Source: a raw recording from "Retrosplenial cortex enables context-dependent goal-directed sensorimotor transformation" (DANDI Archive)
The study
Thirsty head-fixed mice lick for water within 1 s of a 3 ms single-whisker deflection, rewarded only in one of two background noises (alternating every 20 trials); licking after a 10 ms tone is always rewarded. The authors ask how context changes cortical activity flow from sensation to movement.

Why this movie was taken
One of many widefield recordings with a calcium indicator or calcium-insensitive control. Awake mouse PB173, left dorsal cortex through cleared skull. jRGECO1a (line inferred): brighter means more population calcium, but blood volume and movement also alter brightness. One dF/F panel, each pixel's 25th percentile subtracted, black -2.6% to white +10.4%; no haemodynamic, motion or bleaching correction. Anterior right, lateral up, midline at bottom; top right corner is outside the brain. Frames average 15 raw frames (0.15 s each), 0 to 29.85 s; cells unresolved. Pixels 27.8 µm, enlarged 2x (unclear if before enlargement). Brown noise (whisker rewarded): whisker 2.9 s, lick ~3.3; whisker 15.3 s, lick ~15.7; tone 23.8 s, lick ~24.2; all watered. Other movements unlisted. Approximate positions (x from left, y from top, %): whisker S1 36,42; whisker S2 34,26; auditory 26,18; tongue/jaw S1 61,41; tongue/jaw M1 74,52; anterolateral motor 80,66; whisker M1/M2 70,81; retrosplenial 43,90.

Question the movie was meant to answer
Does brightness change around whisker, tone and licking, and where and when?

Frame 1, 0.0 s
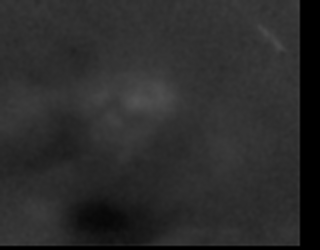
The left dorsal cortex of a thirsty, awake mouse is between trials and mostly near its resting level, with modest regional differences. Each pixel pools calcium signals from many neurons and their processes, presumably through jRGECO1a, so brightness reports population activity mixed with blood-volume and movement effects.

Whisker deflection normally reaches whisker S1 through brainstem and thalamus. S1 then excites whisker S2 and whisker motor cortex within tens of milliseconds, while tones engage auditory cortex. Frontal and tongue/jaw motor areas help turn either cue into licking, which feeds back to tongue/jaw S1. In brown noise the whisker cue predicts water, so the recording can show which areas change around whisker, tone and lick. With 0.15 s frames, the fastest S1-to-S2 steps will merge.

The first whisker stimulus is still 2.9 s away. Cortex between whisker S1 and tongue/jaw S1 is already slightly raised, with a fainter rise in whisker S1, while posterior medial cortex near retrosplenial is well below the rest. These patches probably reflect spontaneous activity or unlisted whisking, face or body movement; a slow haemodynamic change could contribute, particularly to the dark patch. Frontal motor areas are near baseline, giving no sign of a large lick-related response yet.

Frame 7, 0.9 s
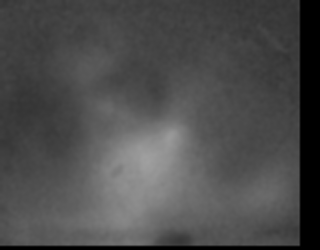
A broad, spontaneous activation is building across medial sensorimotor cortex, two seconds before any whisker cue. Until 0.5 s, small patches around whisker S1 and behind tongue/jaw S1 only fluctuate. From about 0.6 s, cortex medial to whisker S1, probably limb and trunk sensorimotor areas, brightens steeply, with a focal peak by 0.9 s at its anterior-lateral edge, perhaps forelimb S1. Anteromedial frontal cortex rises more weakly from 0.8 s, followed by cortex around whisker S2 and auditory areas, while whisker S1 stays modest.

This pattern suggests a limb or postural movement, driving motor output and somatosensory feedback together, though an internally generated wave is possible. The rise within 0.3 s is fast for blood-volume change, favouring calcium; small fixed marks change at the same time, so slight brain motion may add to it.

The dark patch near retrosplenial cortex lifts, returns and lifts again within 0.6 s, which weakens the earlier slow-haemodynamic explanation.

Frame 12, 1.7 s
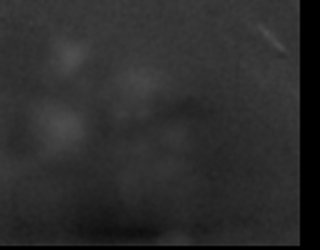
The broad medial sensorimotor activation ends, giving way to small, separate active zones. Frontal and posterior medial cortex fade mostly between 1.1 and 1.2 s, while the probable limb and trunk core lasts until about 1.4 s and is nearly gone by 1.5 s. This sub-second decline fits neurons quieting as calcium clears and the indicator unbinds, as expected if a brief movement had ended. Fixed marks shift in contrast around 1.2 s, so motion may sharpen the apparent drop.

From 1.4 s, cortex anterior-lateral to whisker S1, perhaps snout or anterior whisker S1, brightens, peaks at 1.5 s and fades. A patch behind whisker S1, probably lateral visual cortex, builds alongside it and persists, and one near auditory cortex is clear by 1.7 s. With no listed cue yet, spontaneous activity or facial movement is likelier than a task response.

Near retrosplenial cortex, the signal drops sharply at 1.7 s, perhaps reduced activity, with delayed blood-volume change or motion possible.

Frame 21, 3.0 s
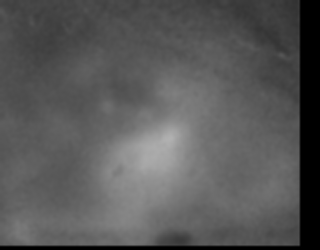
Mouse PB173's cortex switches from local whisker and visual activity to near-global activation around the first whisker deflection at 2.9 s. Beforehand, whisker S1 builds without a cue from 1.8 s, peaks near 2.3 s and fades by 2.7 s, as probable lateral visual cortex brightens behind it, probably from whisking or spontaneous activity. The posterior medial signal deepens at 1.8 s and largely recovers by 2.4 s, too quick for a slow blood-volume change alone.

In the frame spanning 2.85–3.0 s, medial, limb and frontal cortex already rise by about 1–3% while whisker S1 gains less than 1%, so the surge starts with the cue or just before it. By 3.0 s almost all regions brighten, most strongly limb and trunk cortex, peaking again in probable forelimb S1. Whisker S1 rises about as much as cortex in general but holds a small focus, perhaps the stimulated whisker's column; a focus at this site also follows deflections in other recordings from this mouse.

A body movement or arousal, perhaps partly cue-triggered, probably outweighs a modest sensory response. The lick is still about 0.3 s away, so lick feedback is unlikely. Fixed marks reverse contrast, so brain motion probably contributes, and S1-to-S2 order is unresolved.

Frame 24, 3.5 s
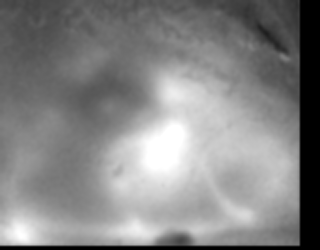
Mouse PB173's cortex moves into its first lick (~3.3 s) with activity spreading from limb sensorimotor cortex into orofacial and frontal motor areas. The probable limb and trunk core, including forelimb S1, surges by 3.1 s, before the listed lick, then exceeds the display maximum, so its later peak is hidden. This supports preparatory or accompanying body movement rather than lick feedback alone.

Near whisker S2 and auditory cortex, an elongated patch stands out at 3.1 s, then blurs, possibly a whisker-evoked response; the whisker S1 focus stays weak.

At 3.3 s a patch beside tongue/jaw S1 jumps, probably orofacial drive and feedback as the tongue and jaw move. Tongue/jaw M1 and anterolateral motor cortex brighten broadly through 3.5 s. A thin curved band near whisker motor cortex, faint at 3.1 s, strengthens with retrosplenial and posterior midline foci. Similar lines and a bright midline appear in a calcium-insensitive control mouse, so the band is probably a vessel, and blood or motion probably adds to the midline foci. Fixed marks sharpen from 3.3 s, so lick-linked brain motion probably contributes, and delayed blood-volume change could begin to add.

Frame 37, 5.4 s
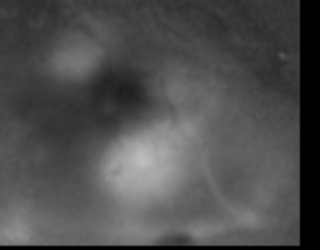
Mouse PB173's cortex passes from the lick-related surge into patchy, declining activity. The patch beside tongue/jaw S1 stays strong to 4.2 s, then falls with tongue/jaw M1 and anterolateral motor cortex by 4.7 s, as if orofacial drive and feedback had eased. All three partly rebound at 5.0–5.3 s, perhaps as licking or mouth movement resumes; the frontal fixed mark persists alongside and is gone by 5.4 s.

Limb cortex follows its own course: a strong forelimb S1 focus returns at 4.2 s, then activity moves to a posterior-medial site, perhaps hindlimb or trunk S1, peaking at 4.5 s, fading by 5.1 s and partly recovering, probably postural adjustment.

Retrosplenial and posterior midline foci and the curved band peak together at 3.8–4.2 s and rebound around 5 s. Shared arousal could link them, but a calcium-insensitive control mouse shows similar lines and midline brightening, so vessels or motion probably contribute.

The auditory/S2 patch strengthens at 4.1 s and persists, perhaps driven by lick or reward sounds. Anterior-lateral whisker S1 darkens from 4.4 s and is below rest by 5.1 s, through suppression or delayed blood-volume change.

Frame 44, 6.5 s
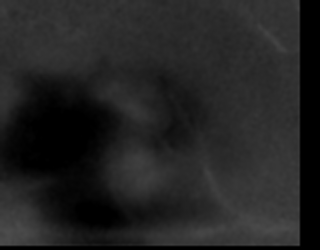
Mouse PB173's cortex leaves the active state that outlasted the lick, then falls into a deep, regional low. The limb and trunk core and the auditory/S2 patch stay strong through 5.7 s, then drop steeply by 6.2 s as frontal motor areas settle near rest. A bout of postural movement or arousal probably ended, with calcium clearing as neurons quieted.

Whisker S1 follows a different course: its anterior-lateral dark zone mostly recovers by 6.0 s, too fast for a slow blood-volume change alone, and a small focus emerges at 5.7 s and shifts slightly anterior-lateral, perhaps from whisking.

Medial cortex near retrosplenial darkens first, at 6.3 s. By 6.5 s a large territory behind whisker S1, probably visual and parietal cortex, drops below the display minimum, hiding its depth. The speed suggests neurons pausing together, as in quiet-wakefulness down states, though it is brisk even for indicator decay. Fixed marks change little at this step, so motion alone fits poorly.

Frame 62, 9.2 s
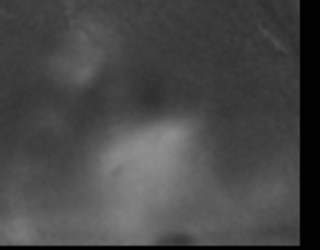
Mouse PB173's posterior cortex pauses more than once, rebounds, then the sensorimotor network reactivates with no listed cue or lick. Probable visual and retrosplenial cortex partly recover at 6.6 s, then visual cortex falls below the display minimum again by 6.8 s and recovers from its edges by 7.4 s. By 7.8 s it holds a bright focus where it was darkest, fading by 8.7 s. This supports a down state followed by rebound firing, but dips 0.3 s apart could also belong to an oscillation: bouts near 5 Hz occur together in visual and retrosplenial cortex of awake mice (PMC12894671), too fast for these frames to follow.

Whisker S1 shows only weak, shifting foci, probably whisking or spontaneous activity. Limb cortex dips at 7.7 s and medial cortex near retrosplenial at 8.7 s, so regions pause at different times.

By 9.2 s the limb and trunk core, including probable forelimb S1, brightens strongly, with auditory/S2, posterior midline and medial frontal cortex. This resembles 0.9 and 3.0 s, so much of the 3.0 s pattern may reflect movement or arousal rather than the whisker cue. Fixed marks change contrast, so motion probably contributes.

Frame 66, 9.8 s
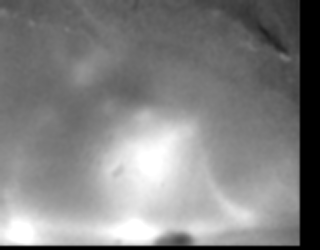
Limb and trunk sensorimotor activity builds, then joins a near-global surge resembling the one around the 3.3 s lick, but with no listed cue or lick. The core, including probable forelimb S1, climbs to 9.4 s and holds at 9.6 s, while the auditory/S2 patch strengthens and widens. By 9.8 s almost all cortex brightens within one frame; limb, retrosplenial and posterior midline foci reach the display maximum, and the whisker-motor band sharpens.

This two-step course would fit a small postural adjustment growing into vigorous movement with whisking and arousal. The band and midline foci rising together again weakens a lick-specific explanation for them. Tongue/jaw S1 gains only the broad rise, consistent with little orofacial drive, and whisker S1 stays comparatively weak, so any whisking is unproven.

The anterolateral fixed mark turns sharply dark and small lateral marks appear at 9.8 s, so brain motion probably inflates this jump.

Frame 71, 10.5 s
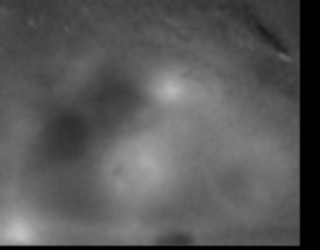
Mouse PB173's cortex comes off the uncued surge in stages, as an orofacial zone takes over. The retrosplenial and posterior midline foci and the whisker-motor band, still strong at 9.9 s, collapse together by 10.1 s. That is abrupt for indicator decay, so brain or vessel motion probably inflated them, and shared arousal now looks less sufficient as an explanation. The posterior midline focus partly recovers from 10.2 s while retrosplenial cortex stays low, so they can separate.

The limb and trunk core instead fades steadily from 10.1 to 10.5 s, as expected when movement-related firing eases and calcium clears.

A focus beside tongue/jaw S1, at the same site as the patch around the 3.3 s lick, emerges at 9.9 s and stands out increasingly to 10.5 s, while tongue/jaw M1 and anterolateral motor cortex stay moderately raised. An unlisted lick or other mouth or face movement is likely, so this pattern does not by itself mark a cued lick. Anterior-lateral whisker S1 darkens alongside, perhaps through suppression or delayed blood-volume change. Probable visual cortex dips sharply at 10.5 s, possibly another local pause.

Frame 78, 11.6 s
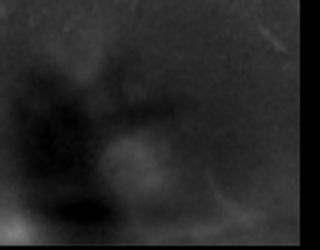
Mouse PB173's cortex settles after the uncued surge, ending in another regional pause. The orofacial focus fades from 10.7 s and is nearly gone by 11.1 s, while the limb and trunk core brightens again by 10.8 s, rebounds at 11.3 s and then fades. A short postural adjustment probably outlasted the face movement.

Whisker S1's dark zone deepens to 11.1 s, then shifts toward the border with limb cortex as its original site partly recovers. Suppression beside active cortex is possible; delayed blood-volume change may contribute.

Probable visual cortex recovers from its 10.5 s dip by 10.7 s, then plunges at 11.6 s. Medial cortex near retrosplenial darkens first, at 11.4 s, repeating the 6.3–6.5 s order and supporting a recurring down state. The posterior midline focus instead returns, so neighbouring regions differ.

The whisker-motor band turns dark at 11.1 s and pale by 11.4 s, so vessel motion now looks likelier than whisking drive for this band.

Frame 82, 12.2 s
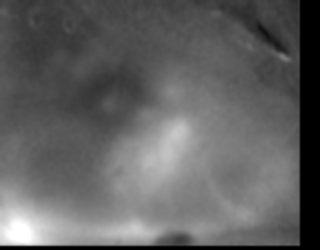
Mouse PB173's cortex comes out of its pause straight into another uncued sensorimotor activation. Medial cortex near retrosplenial starts recovering at 11.7 s, while probable visual cortex deepens below the display minimum and the limb core dims. At 11.8 s limb and medial frontal cortex rise together as the visual low retreats posteriorly; it is mostly gone by 12.0 s. Arousal or movement onset probably ended the down state. Visual cortex shows no bright rebound focus, so the rebound seen at 7.8 s does not always follow.

Limb cortex climbs steeply by 12.2 s, peaking again in probable forelimb S1. Posterior midline cortex reaches the display maximum and retrosplenial cortex rises, but auditory/S2 cortex barely joins, unlike at 9.2 s. Fixed marks change from 11.8 s, linking the surge to movement and possibly inflating it.

Whisker S1 stays relatively dark except for a small central focus. Since no whisker cue is listed here, the similarly small 3.0 s focus is weaker evidence of an evoked response.

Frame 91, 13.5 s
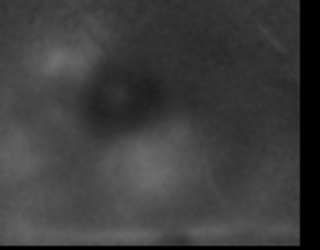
Mouse PB173's limb sensorimotor cortex stays active through a long uncued bout, with its focus moving between body territories, then quiets abruptly. Activity centred on probable forelimb S1 at 12.3 s moves posterior-medially by 12.6 s, perhaps to hindlimb or trunk S1, then expands back toward forelimb cortex at 13.2 s. Successive limb and postural movements would fit. A focus also stands beside tongue/jaw S1 at 12.3–12.6 s with tongue/jaw M1 and anterolateral motor cortex raised, so mouth or face movement probably accompanied the bout, though no lick is listed.

Posterior midline cortex falls sharply by 12.8 s, briefly rebounds, and frontal cortex dims by 13.1 s, so the limb core outlasts the wider activation. The anterolateral fixed mark fades by 12.6 s, so motion alone explains this persistence poorly.

By 13.5 s the core has lost most of its signal within 0.3 s, probably as movement-related firing stopped. Whisker S1's dark zone widens and deepens in the same step, too quickly for delayed blood volume alone, so reduced firing probably contributes.

The auditory/S2 patch is clear only from 12.6 s and outlives the limb surge. With no listed tone or lick, self-generated sounds or spontaneous activity are possible, so its earlier persistence need not reflect lick or reward sounds.

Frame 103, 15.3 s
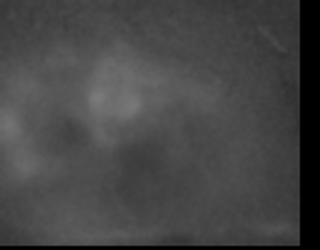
Mouse PB173's cortex falls into repeated posterior pauses, then whisker S1 becomes active around the second whisker deflection (15.3 s). After the limb core and auditory/S2 patch fade by 13.8 s, medial cortex near retrosplenial drops at 13.9 s and probable visual and parietal cortex by 14.1 s, partly below the display minimum. The stable anterolateral mark makes motion a poor explanation, supporting a down state after movement.

Firing does not stop everywhere: an arc crosses whisker S1 to a focus behind it at 14.1 s, then breaks into small foci, perhaps from whisking or local spontaneous activity. Both posterior regions partly recover by 14.6 s; visual cortex falls again at 14.7 s, and by 14.9 s a still wider low includes retrosplenial cortex, mostly lifting by the next frame. The pauses therefore recur rapidly.

Two whisker S1 foci are already present at 15.2 s, just before the cue. At 15.3 s S1 brightens further and toward S2 while limb cortex stays low. A whisker response may add to this, but its onset preceded the deflection and posterior visual foci brighten too, so recovery from the pause or whisking probably contributes. Tongue/jaw and frontal motor areas show only a broad, modest rise before the lick.

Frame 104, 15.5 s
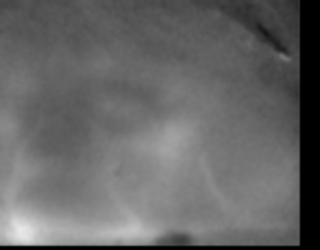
Mouse PB173's cortex switches, within one frame and about 0.2 s before the listed lick, from local whisker S1 activity to a near-global rise. Limb cortex, low at 15.3 s, brightens most clearly in probable forelimb S1, while tongue/jaw and frontal motor areas gain a broader signal without a distinct focus. Arousal or body movement recruited by the whisker cue is likely, and lick preparation may be mixed in; lick-contact feedback should come later.

Whisker S1 does not share the jump: it stays near its 15.3 s level while its two foci lose prominence and its anterior-lateral part dims, so it now looks dim beside its neighbours. A brief sensory volley could end this way, but so could spontaneous activity, and because the foci began before the cue, this change does not favour either.

Posterior midline and retrosplenial foci jump together and the whisker-motor band reappears, as at 9.8 s without a cue. The anterolateral fixed mark flips to dark, so brain or vessel motion probably inflates these changes, and their size cannot be read as firing alone.

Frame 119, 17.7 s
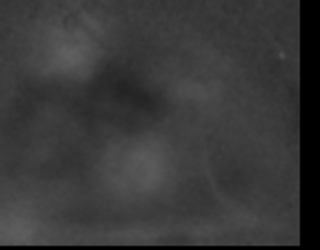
Mouse PB173's cortex enters a strong orofacial and motor state around the second lick (~15.7 s), then shuts it down in stages. By 15.8 s a focus beside tongue/jaw S1 joins broad activity across tongue/jaw M1 and anterolateral motor cortex, probably combining motor drive with tongue and jaw feedback. The same site lit up around the first lick, but also at 9.9–10.9 and 12.2–12.8 s with no listed lick, so it more safely marks mouth or face movement than cued licking. It weakens by 16.5 s and rebounds by 17.0 s, perhaps as drinking resumes; single licks are unresolved.

Limb activity shifts posterior-medially, peaks at 16.5 s and outlasts the orofacial focus at 17.4 s, suggesting separate postural activity.

The retrosplenial and posterior midline foci and whisker-motor band fade in steps from 16.6 s and are largely gone by 17.4 s as the anterolateral mark clears, so movement probably ended and motion had inflated them.

Whisker S1 stays dark beside active cortex, through suppression or delayed blood-volume change. The auditory/S2 patch is strong at 15.9–16.2 s, weakens by 17.0 s, then partly returns at 17.3 s as orofacial activity falls, so lick sounds alone explain it poorly.

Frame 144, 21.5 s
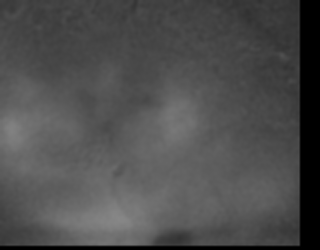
Mouse PB173's cortex goes quiet after the lick bout, passes through visual and retrosplenial pauses while whisker S1 stays active, then enters another uncued surge. As the limb core and auditory/S2 patch fade, medial cortex near retrosplenial darkens by 18.0 s, before probable visual cortex falls below the display minimum at 18.3 s and recovers by 18.9 s. Retrosplenial cortex drops below the minimum at 20.4 and 20.7 s, and a smaller visual low lasts to 20.9 s. Posterior visual cortex then brightens strongly at 21.1–21.3 s, as rebound firing would. These local, shifting lows fit recurring pauses better than global motion.

Whisker S1 holds weak foci at 18.3–18.9 s, and a strong one appears toward S2 at 19.5 s before activity shifts anteriorly by 20.3 s; another focus persists through the later pause. Whisking or spontaneous activity is likely, so the 15.3 s response becomes less certain. Retrosplenial cortex darkens during the 19.5 s focus.

By 21.5 s most cortex brightens, with foci in retrosplenial cortex, at the posterior edge, and between tongue/jaw S1 and forelimb cortex, medial to the lick-linked site, but no distinct limb core. Unlisted face or forelimb movement is possible; newly visible fixed marks suggest brain motion contributes.

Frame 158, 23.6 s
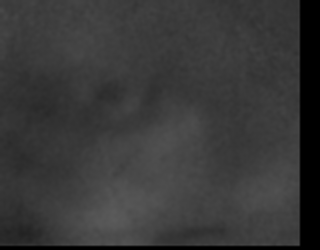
Mouse PB173's uncued surge moves into limb cortex, collapses into a medial pause, and gives way to a quiet spell before the tone (23.8 s). By 21.6 s limb and trunk cortex takes over from the retrosplenial and posterior foci, so limb or postural movement is likely. The auditory/S2 patch brightens too and outlasts limb activity, to about 22.2 s, with no listed sound.

Posterior medial cortex, including retrosplenial, goes dark from 21.9 s, is lowest at 22.1 s, near the display minimum, and mostly recovers by 22.4 s as limb activity disappears. This brief low fits a local down state better than blood volume. Lateral cortex stays active: an arc crosses whisker S1, and a focus behind it, probably lateral visual cortex, lasts to 22.5 s. A similar arc and focus accompanied the 14.1 s pause, suggesting a recurring spontaneous or whisking-related pattern.

By 22.8 s most activity has faded. Limb, retrosplenial and medial frontal cortex rise modestly again at 23.6 s, before the tone, probably from movement or arousal; the anterolateral mark fades too, so slight motion may contribute. Any tone response will start from this changing baseline.

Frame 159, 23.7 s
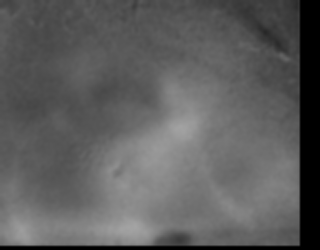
Mouse PB173's cortex shifts within one frame from a modest medial rise to a near-global activation around the tone (23.8 s), well before the listed lick (~24.2 s). Limb cortex rises most clearly, peaking in probable forelimb S1, with an arm reaching laterally to the site beside tongue/jaw S1 that was active around both earlier licks. Body or face movement with arousal is likely, perhaps including lick preparation, but lick feedback should come later.

This frame spans 23.70–23.85 s, so most of it precedes the tone, and limb, frontal and retrosplenial cortex were already rising at 23.6 s. The activation therefore probably began before the sound, as a spontaneous or anticipatory movement. Auditory cortex gains only the broad rise, with a weak patch toward S2 and no distinct focus, so this frame gives no clear sensory tone response.

Whisker S1 stays comparatively dim. Retrosplenial and posterior midline foci jump with the whisker-motor band while the anterolateral mark turns dark, as at 9.8 and 15.5 s, so brain or vessel motion probably inflates the rise.

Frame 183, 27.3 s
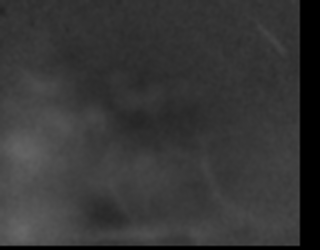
Mouse PB173's cortex moves through the rewarded tone lick (~24.2 s), then hands activity from orofacial to limb and posterior networks before going quiet. The focus beside tongue/jaw S1 and broad frontal motor activity are already present at 23.9 s, before the listed first lick, so lick-contact feedback cannot start them; lick preparation, mouth opening or another face movement could. They persist to 24.9 s, probably with licking.

An auditory/S2 patch appears in the same 23.9 s frame, just after the tone, and stays strong to 24.3 s. Its timing fits a tone response and is too early for lick sounds, but similar patches occurred without a tone and the movement surge coincides.

From 25.1 s limb cortex surges, the orofacial focus is nearly gone by 25.4 s, and probable visual and parietal cortex brighten to a peak near 25.7 s, probably with postural movement or arousal. The posterior midline focus collapses as the anterolateral mark clears, again implicating motion there.

Whisker S1 stays dark beside this activity, and remains a sharply bordered low at 26.4 s as its neighbours quiet, through suppression or delayed blood-volume change. At 27.3 s probable visual cortex shows a weak focus while medial cortex near retrosplenial dips, perhaps a smaller local pause.

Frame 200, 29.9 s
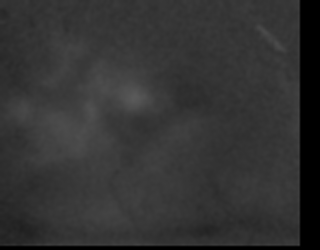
Mouse PB173's cortex ends the recording with rapid posterior pauses and rebounds, then uncued activity in whisker S1, without a lick-like frontal surge. Probable visual and retrosplenial cortex drop at 27.6 s, partly recover at 27.8 s, then fall together at 27.9 s, below the display minimum over about 15% of the field, and recover by 28.1 s. The steady anterolateral mark makes motion a poor explanation. Fast posterior lows also occur in other recordings from this mouse but hardly in a calcium-insensitive control mouse, supporting a neuronal pause, or part of an oscillation too fast for these frames.

Whisker S1 stays active toward S2 through that pause, until 28.1 s, then darkens by 28.2 s as a smaller low remains just behind it, in probable visual or parietal cortex. A bright focus replaces that low by 28.5 s amid broad posterior activity, fitting rebound firing.

By 28.9 s a sharp focus stands in whisker S1 and another between tongue/jaw S1 and forelimb cortex, medial to the lick-linked site, as limb cortex rises modestly. Whisking with face or limb movement is possible, as is spontaneous spread. Most signal fades by 29.4 s, and anterior-lateral whisker S1 forms a new focus by 29.9 s. These uncued whisker foci further weaken the 15.3 s foci as evidence of an evoked response.

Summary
The dorsal cortex of this mouse works as linked sensory and motor territories whose pooled activity, reported presumably by jRGECO1a, follows movement and arousal as much as cues. In other work, whisker input evokes focal S1 and S2 responses before activity spreads to whisker and tongue/jaw motor areas (PMC8285666).

Here, limb and trunk sensorimotor cortex activated without a cue at 0.9, 9.2–9.8 and 12.2–13.2 s, probably with body movement. Near-global rises came around the whisker deflections (2.9–3.0, 15.5 s) and tone (23.7 s). A focus beside tongue/jaw S1 joined broad frontal motor activity from 3.3 and 15.8 s, about when licking began, and from 23.9 s, before the listed lick; the same site was active without a listed lick at 9.9–10.9 and 12.2–12.8 s. Between bouts, posterior cortex fell into brief lows (6.5–7.2, 11.6, 14.1, 14.9, 18.3, 20.4–20.9, 27.9 s), probably pauses in firing. The recording ended with local activity in whisker S1, without a lick-like frontal surge.

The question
The movie answers this partly. Brightness clearly changes around all three cues and licks. The most repeatable pattern near licks is the orofacial focus with frontal motor activity (3.3–4.2, 15.8–17.0, 23.9–24.9 s), but its uncued appearances mean it may mark mouth or face movement generally.

Whisker responses are uncertain. At 3.0 s S1 holds a small focus at a site that also lights after deflections in this mouse's other recordings, but it appears uncued too (5.7, 9.9, 12.2, 28.9 s). At 15.3 s S1 brightens more, but its foci were already present before the cue. An auditory/S2 patch appears at 23.9 s, just after the tone and before the lick, which fits a tone response, though similar patches occur without a tone.

The surges at 2.9 and 23.7 s began with or before their cues, one at 9.8 s had no listed cue or lick, and fixed marks changed with all of them, so movement, arousal and brain motion confound the rest. Three trials and 0.15 s frames cannot resolve S1-to-S2 order or context effects.

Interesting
1. Posterior cortex pauses repeatedly, often after movement, with medial cortex near retrosplenial darkening before visual cortex at 6.3, 11.4, 13.9 and 18.0 s, while whisker S1 can stay active (14.1, 27.9 s). A calcium-insensitive control mouse showed almost no such fast lows, so I am moderately confident they are neuronal. They could be local down states or part of a visual–retrosplenial oscillation near 5 Hz, known in awake mice (PMC12894671). The unaveraged 10 ms frames, electrode recordings and pupil tracking would separate these.

2. Whisker S1 often darkens beside active cortex (5.4, 13.5, 17.7, 26.4 s). Local inhibition or reduced input could cause it, as could delayed blood-volume change, so my confidence is low to moderate. Haemodynamic correction, more calcium-insensitive controls and interneuron imaging would separate these.

3. Limb activity shifts between probable forelimb S1 and a posterior-medial site (3.5–4.5, 12.3–13.2, 15.5–16.5, 23.9–25.2 s), and can outlast the orofacial focus. Successive limb and postural movements may accompany waiting and drinking. The shift is fairly clear; its cause is a guess. Limb video, paw-touch mapping and motion-corrected imaging would test it.

